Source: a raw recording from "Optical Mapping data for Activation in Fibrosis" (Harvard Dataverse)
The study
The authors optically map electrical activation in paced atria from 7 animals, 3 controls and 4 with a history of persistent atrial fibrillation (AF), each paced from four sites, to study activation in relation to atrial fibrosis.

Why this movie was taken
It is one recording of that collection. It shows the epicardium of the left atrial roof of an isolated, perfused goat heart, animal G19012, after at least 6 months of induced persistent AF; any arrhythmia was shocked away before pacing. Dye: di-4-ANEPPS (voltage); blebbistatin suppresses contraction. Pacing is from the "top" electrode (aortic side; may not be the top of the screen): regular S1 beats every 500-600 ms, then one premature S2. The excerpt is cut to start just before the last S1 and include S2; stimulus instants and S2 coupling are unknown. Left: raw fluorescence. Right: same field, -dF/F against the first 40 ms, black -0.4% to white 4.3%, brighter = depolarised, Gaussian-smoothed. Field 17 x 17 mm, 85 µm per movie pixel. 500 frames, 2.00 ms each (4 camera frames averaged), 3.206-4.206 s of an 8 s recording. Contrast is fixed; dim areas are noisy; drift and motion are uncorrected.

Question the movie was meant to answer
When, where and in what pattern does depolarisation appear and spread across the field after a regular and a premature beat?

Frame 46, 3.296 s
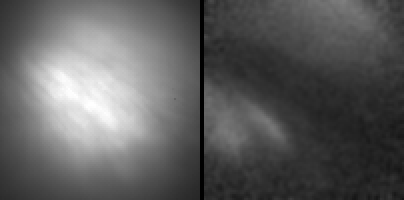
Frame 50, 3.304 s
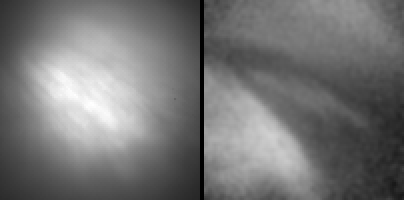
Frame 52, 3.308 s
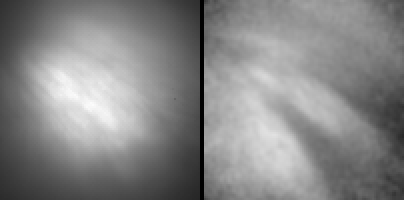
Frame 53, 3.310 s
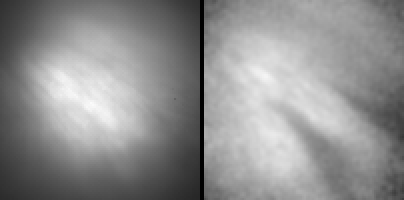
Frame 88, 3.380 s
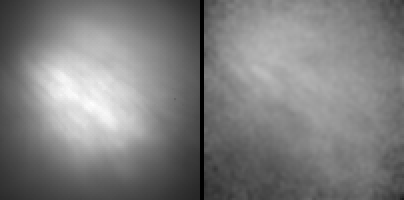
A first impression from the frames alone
About 10 mm of one bundle fires almost at once in both beats. Frames show the bundle's myocytes appearing faintly along about 10 mm by 3.304 s, then brightening together by 3.308-3.310 s. S2 repeats this at 3.605-3.613 s. The notes measured about 2 ms from the joining end to the far end, an apparent 3 m/s, against 0.7-0.9 m/s in the neighbouring muscle. Ordinary end-to-end atrial conduction is usually slower than 3 m/s. Inference: a deeper bundle or endocardial layer runs ahead and excites this strand from below along its length. Alternatives are sideways charging from a neighbour, a front that meets the bundle nearly broadside, or a very fast surface strand. The muscle on both flanks fires later, which weakens sideways charging and a broadside surface front.

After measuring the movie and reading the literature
A muscle strand lights up from its middle
In one goat atrium with a history of atrial fibrillation, about 11 mm of one muscle strand became active within about 2 ms, earliest near its middle rather than at an end, on both recorded beats; excitation arriving from deeper muscle is the likeliest but untested reason.

No test of depth could be run: there are no unaveraged frames, other pacing sites of this animal, endocardial recordings or sections, and the one optical hint of depth came out against a rising wave.

What is seen, in one strand of one animal on 2 of 2 beats, is this. A strand crossing the field obliquely becomes active along 11 mm within 1.9-2.4 ms. The first reader was right about that, but wrong about direction. On 36 of 36 combinations of line, beat and timing rule (overlapping lines, so not independent) the earliest point lies inside the strand, not at its joining end. Both ends follow 1.6-2.4 ms later, and the pattern correlates 0.94-0.99 between beats. Beside the middle, muscle about 2 mm away fires 2.6-4.8 ms later. A one-way surface front at 0.8 m/s would need about 13.5 ms.

The island is not clean. It is closed in 3 of 4 beat-by-method maps, and at about 1-2 ms it is no deeper than about one frame. In S1 the upper-left flank fires almost as early, and at the joining end the flank leads the strand. A surface front arriving from that side is therefore not excluded.

The best explanation, at about 50%, is a broad subsurface front arriving nearly parallel to the strand. Its '3 m/s' would then be a rate of arrival, not of conduction. The long early foot above the strand fits deep-before-surface activation, though scattered light can make feet. The strand core's upstroke shape does not show a wave rising.

Could the recording have produced it? Frame averaging, smoothing and blur alone do not. Depth averaging can: if a deep layer firing together supplies 70% of the light, slow surface conduction would look simultaneous; at 30% it would not.

By one fixed criterion, 0 of 5 other movies have such an island in both analysed beats; by half-rise timing the main movie fails it too. One other AF-history animal shows a similar island in a single beat. Speeds above 2 m/s are commonest in the two controls, so nothing here is shown to be caused by AF.

The matched paper studies conduction slower than 0.2 m/s and does not describe this. The nearest opened result is mid-entry and simultaneous excitation in human Bachmann's bundle (PMC7355925); simultaneous areas are also known (PMC8658171). What remains new is a finely timed paced goat example, stable across two beats.

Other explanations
1. A surface front meets the strand obliquely or broadside from the upper-left flank. For: that flank is within about 0.3 ms of the strand minimum in S1, and fires before the joining end of the strand. Against: in S2 dV/dt it is 1.8 ms later, and beside the middle and far half the upper flank is 2.6-10 ms later than the strand minimum. About 18%.
2. A fast superficial strand entered at its middle by a small connection, conducting both ways at 2-3.5 m/s. For: V-shaped timing; core upstroke near 0.5. Against: faster than the 1.7 m/s quoted as fastest in Bachmann's bundle; depth averaging could inflate about 1.5 m/s. About 14%.
3. Depth averaging alone: a simultaneous deep layer supplies most of the light and hides slow surface conduction. For: at 70% deep weight the simulation gives 0.8-1.4 ms spread. Against: at 30% it does not, and this still needs a deep layer firing together along the strand. As the whole cause about 10%; as a contributor likely.
4. Sideways charging or scattered light from the early lower-left area. Against: the strand's own steep upstroke comes 8-10 ms after that area, while muscle between fires later still. About 5%.
5. Ordinary end-to-end conduction or a processing artefact. Against: simulation, repeat in S2, noise level. About 3%.

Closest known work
PMC7355925 (opened in passages), nearest: human Bachmann's bundle in sinus rhythm; 'mid-entry' includes simultaneous excitation or a wave emerging focally mid-array, in 116 of 304 patients, more often with AF history. Same: mid-bundle emergence and near-simultaneity. Differs: human, 2 mm electrodes, sinus rhythm; our strand is unnamed. Left as new: one paced goat roof strand with sub-frame optical timing, stable between two beats 302 ms apart.
PMC8658171 (opened in passages): simultaneous areas (apparent speed >1.7 m/s), more with inducible AF. The authors think truly fast conduction very unlikely, say the areas did not resemble emerging waves, and cannot exclude remote activity. Differs: electrograms, sinus rhythm; our signal is optical, with its own depth averaging.
PMC7047215 (opened in passages): simulation plus human mapping of endo-epicardial dissociation and breakthrough in AF. Differs: fibrillation, not pacing.
PMC4400155 (opened in passages): optical upstroke combines depth-weighted and lateral-scatter parts, rabbit ventricle. Supports the caution.
PMC8496790: source, opened.
PMC6798176, PMC11584087, PMC13098657: seen in search only.

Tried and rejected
- Ridge-of-minimum timing across the strand: simulation showed it gives about 1.5 ms whatever the true speed. Replaced by fixed lines and a strip.
- Raw 50% crossing: biased by slow feet; no closed island.
- My first claim that no surface route could explain a mid-strand start: too strong. The island is shallow, open in 1 of 4 maps, and the upper-left flank is nearly as early in S1.
- Upstroke shape as proof of a deep source: came out against it in the strand core.
- Depth mixing as artefact: not excluded at 70% deep weight.
- S1-S2 interval is about 302 ms; no conclusion on strong prematurity.

